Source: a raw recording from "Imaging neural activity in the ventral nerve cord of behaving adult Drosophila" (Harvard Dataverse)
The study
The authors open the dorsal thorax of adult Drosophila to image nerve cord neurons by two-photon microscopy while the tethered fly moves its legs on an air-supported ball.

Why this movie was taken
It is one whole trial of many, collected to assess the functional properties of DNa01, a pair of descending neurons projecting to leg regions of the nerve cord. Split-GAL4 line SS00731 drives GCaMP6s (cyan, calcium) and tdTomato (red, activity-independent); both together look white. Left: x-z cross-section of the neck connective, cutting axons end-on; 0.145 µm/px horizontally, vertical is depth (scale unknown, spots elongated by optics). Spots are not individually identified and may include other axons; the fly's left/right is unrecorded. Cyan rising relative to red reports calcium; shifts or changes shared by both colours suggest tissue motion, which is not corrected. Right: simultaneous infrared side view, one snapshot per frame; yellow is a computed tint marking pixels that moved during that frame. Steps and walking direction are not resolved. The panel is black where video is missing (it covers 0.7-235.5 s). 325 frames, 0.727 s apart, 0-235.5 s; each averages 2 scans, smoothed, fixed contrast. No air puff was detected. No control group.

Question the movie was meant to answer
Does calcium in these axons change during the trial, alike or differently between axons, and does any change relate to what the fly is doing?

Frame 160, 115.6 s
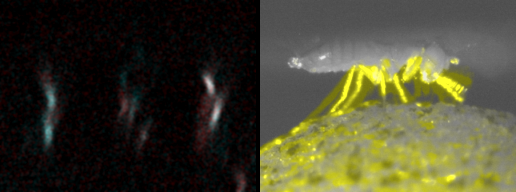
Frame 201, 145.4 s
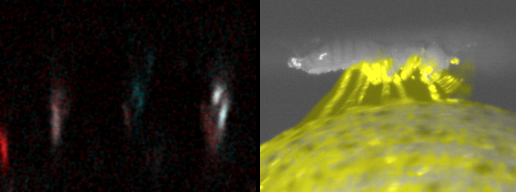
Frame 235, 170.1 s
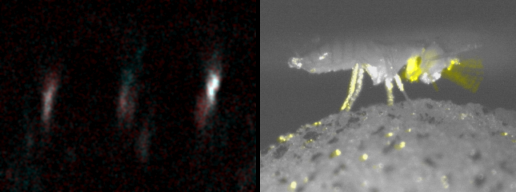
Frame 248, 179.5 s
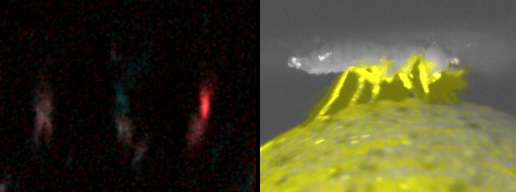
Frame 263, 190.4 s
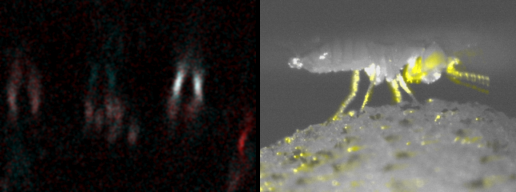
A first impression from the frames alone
The two putative DNa01 axons exchange their calcium lead without any halt. Frames: at 134.5 s the once-forked axon is GCaMP-rich while its partner leans toward tdTomato. Both carry GCaMP at 141 s, and by 145.4 s the opposite axon leads while the once-forked one leans toward tdTomato. Legs and ball move in every sampled frame. Similar reversals occur at 50-58, 152-155 and 227-232 s. The notes give a negative correlation between the two GCaMP/tdTomato ratios in sustained movement (about -0.5), while tdTomato signals covary, so shared tissue motion poorly explains it. Known from other work: left-right DNa01 differences accompany turning. Inference: the brain shifts drive from one side to the other, perhaps by mutual inhibition or opposing inputs, within a continuous bout.

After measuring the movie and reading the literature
Two steering neurons trade activity during continuous walking
In one fly that kept walking, calcium in the probable left and right copies of a steering neuron rose on one side as it fell on the other in both of its trials, a pattern already recorded electrically for neurons of this kind and, in this dataset's own paper, already linked to turning.

The fly walks without pause through frames 186-201, and meanwhile the two bright lateral axons trade calcium. The image-left axon goes from GCaMP-rich (log ratio +0.36, frame 187) to GCaMP-poor (-0.45, frame 200); its partner rises from -0.41 to +0.03. The red marker does not mirror this, and the ball keeps moving. The observation is real.

It is systematic in this fly: walking correlations are about -0.4 and -0.5 in its two trials, outside shift nulls, although tdTomato covaries positively. The opposition survives removal of saturated pixels and regression of motion and movement, strengthens away from halts (-0.49), and halves of one axon agree with each other but not with the other axon. Tissue motion or two-scan averaging is therefore a poor explanation.

Several results limit it. Raw GCaMP alone is only weakly opposed here (-0.16). Fourteen of 17 swings are two-sided, but choosing swings of a difference favours that: chance reaches 79%, and the second trial's 20 of 27 is within chance. Two of four long bouts are weak, and the late episodes are mainly falls of the left axon.

Only fly 4, one of three flies, shows the opposition clearly. Fly 3 looks positive overall, but that comes from frames near halts; farther away it turns weakly negative on few frames. Fly 1 has too few walking frames. Both axons fall at 26 of 29 halts, so a shared walking signal hides any opposition in correlations over whole trials.

Whether the opposition is steering is inferred. Yaw is not in the files, and no manipulation was made. The tilt of blur streaks on the ball tracks the left-right difference in both fly-4 trials, with opposite signs for the two axons, but not as a left-right pattern in flies 3 or 1; it was chosen after other proxies failed, and a larger decoder did not transfer. Within the focal episode the tilt is not a simple mirror of the exchange. Brain origin and mutual inhibition are untested.

Little is new. The source paper reports moderate left-right correlation and side-specific events accompanying turns. Later imaging ties the DNa01 right-left difference to rotational velocity during walking, and paired recordings show DNa02 cells anti-correlated in turns and hyperpolarized at stops, with similar steering results for DNa01 and a see-saw circuit proposed. This episode is a slow-calcium view of that pattern.

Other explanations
1. Tissue motion, section change, or two-scan averaging, about 8%. For: large displacements, doubled spots that probably are two displaced scans averaged (inference), a red-only neighbour by the right axon. Motion and movement regressors explain 8-15% of each fly-4 ratio's variance. Against: both colours share the same averaging, tdTomato covaries positively, the opposition survives regression (-0.35, -0.45), and halves of an axon agree. Averaging two scans could blur but not readily invert colour ratios over many frames.

2. Display clipping, about 5% as a full cause. For: about 15 saturated pixels per channel per frame; R sits near 0. Against: r -0.38 without those pixels. Clipping may flatten R's highs, so some swings look one-sided.

3. Opposition unrelated to turning (for example independent slow drifts), about 5%. For: yaw unmeasured; mispaired L and R from different trials also correlate -0.24 and -0.18. Against: true pairs are stronger and peak at lag 0.

4. Spots are not the DNa01 pair, about 2-5%; not individually identified.

5. Mutual inhibition versus opposing upstream inputs: both lie within the best explanation and cannot be separated here.

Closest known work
PMC12279373 (opened; eLife 2025), the nearest: dual right/left DNa02 recordings "anti-correlated when the fly is turning and hyperpolarized when the fly stops moving"; "similar results in dual recordings from DNa01", where rotational velocity follows the right-left firing difference; a see-saw model with contralateral inhibition, stated for DNa02. Same: opposition of the two sides and a joint drop at stops. Differs: electrophysiology with measured yaw; the word anti-correlated is for DNa02.

PMC12778575 (opened; Cell): DNa01 ratiometric calcium in 10 flies, same split-GAL4 halves; right-left difference correlated with rotational velocity, walking only. No pair correlation in passages read.

PMC6197219 (opened): source; side-specific events linked to turning.

PMC9605690 (opened): cites DNa01 turn encoding and tests it across DN populations.

Left as new: only the number for within-walk calcium anticorrelation of the DNa01 pair in one fly, a direct expectation from these papers.

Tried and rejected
Four ROI rules, saturation exclusion and nuisance regression left the effect; split halves supported it. Excluding frames near halts strengthened it in fly 4 and removed fly 3's positive correlation, so my earlier reading that fly 3 lacks the opposition is withdrawn. Swing counting proved a weak test because selection favours opposite changes. Blur strength low versus high on the ball as a yaw proxy: weak in the main trial (0.27 at lag 2), null in the repeat; a 54-feature decoder failed. Mispaired L and R gave -0.24 and -0.18. The first blur run failed on the black first frame.

